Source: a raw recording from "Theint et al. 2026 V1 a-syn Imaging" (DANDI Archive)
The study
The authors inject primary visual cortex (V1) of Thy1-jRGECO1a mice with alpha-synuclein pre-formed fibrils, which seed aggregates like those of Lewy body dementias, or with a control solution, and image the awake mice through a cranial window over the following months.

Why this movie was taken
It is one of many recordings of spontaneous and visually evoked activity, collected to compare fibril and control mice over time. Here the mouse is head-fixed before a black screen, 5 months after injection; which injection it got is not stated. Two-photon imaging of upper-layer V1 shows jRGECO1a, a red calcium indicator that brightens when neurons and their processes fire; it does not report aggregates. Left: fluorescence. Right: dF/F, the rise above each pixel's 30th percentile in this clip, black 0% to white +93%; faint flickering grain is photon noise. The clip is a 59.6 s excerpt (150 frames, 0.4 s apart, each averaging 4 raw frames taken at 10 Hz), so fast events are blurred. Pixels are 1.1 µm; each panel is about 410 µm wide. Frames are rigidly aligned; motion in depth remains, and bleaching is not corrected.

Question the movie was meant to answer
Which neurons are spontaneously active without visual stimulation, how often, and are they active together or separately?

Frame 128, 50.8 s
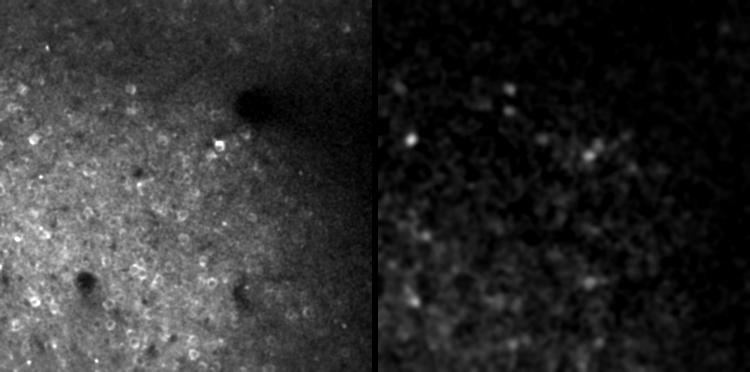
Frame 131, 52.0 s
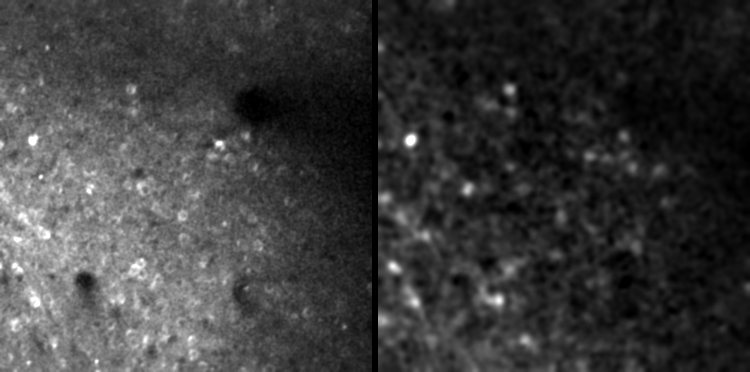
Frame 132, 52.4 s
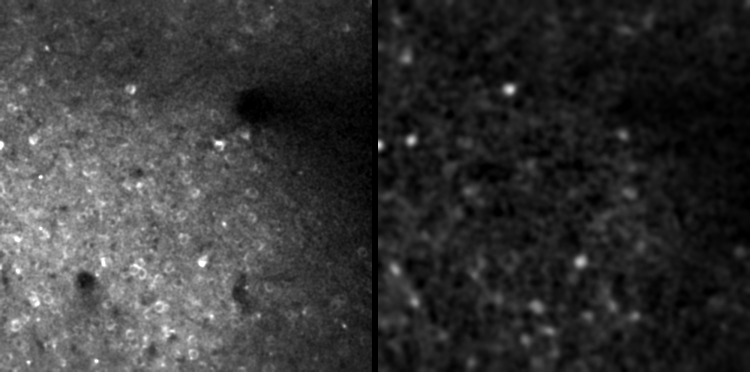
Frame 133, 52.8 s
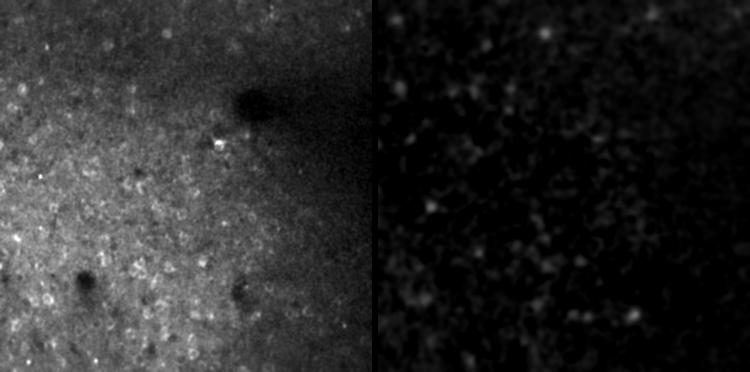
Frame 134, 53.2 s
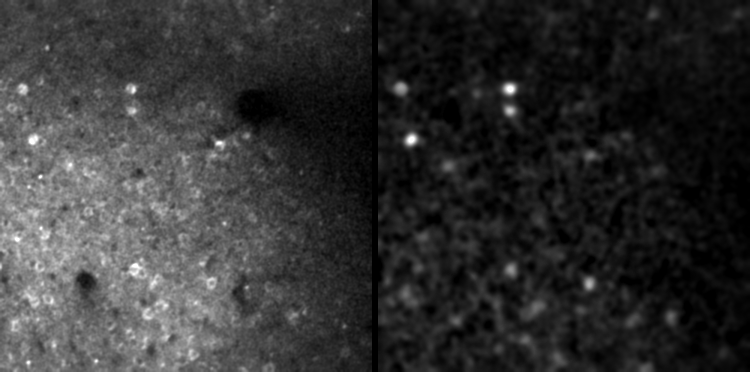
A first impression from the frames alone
The same cells reactivate on successive population waves about 1.2 s apart. Seen: the far soma and both members of the 24 µm pair are active at 50.8 s, 52.0 s and 53.2 s. Neuropil is raised each time and falls to near baseline at 51.2 and 52.8 s. The third wave brings back nearly the same bright trio after a one-sample pause. The notes describe each wave separately and do not mention the regular spacing or the repeated membership. Inference: a recurrent ensemble may be re-entered on each cycle of a slow (roughly 0.8 Hz) fluctuation, as in quiet wakefulness or drowsiness. Alternatives are a faster rhythm, breathing or movement folded into 0.4 s samples, or three chance peaks. Activity at 51.6 and 52.4 s makes the cycle imperfect.

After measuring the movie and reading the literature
A few neurons flash together three times
In one minute of an awake mouse's visual cortex, about nine scattered neurons out of 252 brightened together three times at roughly 1.2-second spacing, but this happened in only one episode and in none of five other clips, so it shows a brief repeated grouping and not a regular rhythm.

Missing tests first. A rhythm cannot be tested properly here: the clip averages four raw frames into 0.4 s samples, covers 60 of 300 s, and has no running, pupil or breathing record. The tests that could be run on a rhythm came out against it or marginal.

What is seen. A bright neuron at one side of the field and a pair 24 µm apart brighten together at 50.8, 52.0 and 53.2 s. Only then do all three exceed 20%; at a looser 15% they also coincide at five other samples, including the 52.8 s trough. Starting from all ten cells active in the first burst, seven return in the second and six in the third, against one or two in the gaps. Nine of 252 cell sites meet a three-burst criterion; other starting frames give two at most, and five other movies give three at most. The whole-field pattern repeats without the trio (r 0.45, 0.37, 0.36).

What is not there. The field does not show three clean waves: it stays level at 51.2 and 51.6 s and dips only at 52.8 s. Lag-1.2 s autocorrelation disappears when the bout is left out. An injected 2% rhythm is clear, but a 1% one would be missed. Across the clip, adjacent population peaks do not usually recruit the same cells.

The main doubt is optical. Contrast of static tissue falls at 52.0 and 53.2 s, and most at 29.2 s, the start of the other large active epoch. Inactive tissue is itself somewhat similar at the three times, and removing its texture components lowers the population similarity to 0.12-0.24, or 0.03-0.14 with five. Yet the most defocused frame does not resemble the bursts at 52.0 and 53.2 s, and only two of the ten first-burst cells are active in it. Focus therefore may add to the wider similarity but is a poor explanation of which cells return.

Cause is untested. I infer a movement or arousal bout from the focus loss alone. The fast troughs suit the 110-180 ms half-decay of this indicator. No disease reading is possible, since the injection is unknown.

Context. Repeatedly activated spontaneous ensembles in awake V1 are known (PMC8376248); only the close three-burst timing of one event is left as new. The source paper could not be opened.

Verdict: real repeated co-activation in one episode of one mouse, ordinary in kind; a 0.8 Hz cycle is not supported.

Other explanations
1. Depth motion or defocus making the same structures reappear: about 12% as main cause. For: contrast loss at 131 and 134; masked inactive-tissue texture is itself similar at the three frames (0.145, 0.113, 0.089; lag-3 95th percentile 0.084); component regression nearly removes the effect. Against: frame 128 has a normal contrast (-0.5 SD); frame 74 does not match; trio peaks reach 1.6-2.6x local background while 95% of resting cell sites are below 1.27x (though the single brightest resting spot reaches 2.35x, and B at 1.61 is close to the brightest resting cell site, 1.58).
2. A genuine rhythm of about 0.8 Hz re-entering one ensemble: about 8%. For: full-clip band power p=0.03 and lag-3 p=0.004 (uncorrected over 6 movies and 2 tests). Against: vanishes without the bout; two intervals; no repeat.
3. Faster rhythm, breathing or heartbeat folded into 0.4 s samples: about 5%, not testable here.
4. Chance among independent cells: about 5%; against it the nulls, though the window was chosen by eye.
5. Alpha-synuclein effect: untestable; injection unknown, aggregates not imaged.

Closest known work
PMC8376248 (opened, passages), nearest: spontaneous ensembles of layer 2/3 neurons in awake mouse V1 are activated repeatedly, above shuffled data, for weeks. Same: area, state, recurrent co-active groups. Different: GCaMP, multi-plane, many sessions; no 1.2 s spacing in the passages read. Left as new: only the close three-burst timing of one event.
PMC8643497 (opened, passages): striatal fibril seeding raises pairwise correlation in somatosensory cortex during whisking, not at rest. Same: awake two-photon imaging in a fibril model. Different: area, measure, known groups.
PMC6181368 (opened, passages): decay times of this indicator in Thy1 mice; nothing on ensembles in the passages read.
PMC4712264 (not opened; abstract opening): slow (<1 Hz) Up and Down transitions in quiescence. PMC6476345 (not opened): delta and slow oscillations in quiet waking. Same frequency range; no such rhythm established here.
The search allowance ended before spontaneous-behaviour papers could be found.

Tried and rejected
Tests that could not be run, though the rhythm claim needs them: power spectrum and recurrence on raw 10 Hz frames and the full 300 s recording; comparison with running, pupil or breathing. Tests that came out against the claim: rhythm; population peaks in general recruiting the same cells (12 adjacent pairs, mean r 0.06, below peak-to-trough 0.16); field return to baseline at 51.2 s; five-component texture regression. Rejected as cause: lateral misalignment. Constant puncta did not track field brightness (r -0.01) but dipped at 29.2 and 52.0 s. Checks ended in script errors, the second after its motion and count results. Processing: 4-frame averaging blurs bursts and could fold a faster rhythm into an apparent 1.2 s spacing; rigid alignment leaves depth motion; the excerpt is 60 of 300 s. None of these invents bright somata.

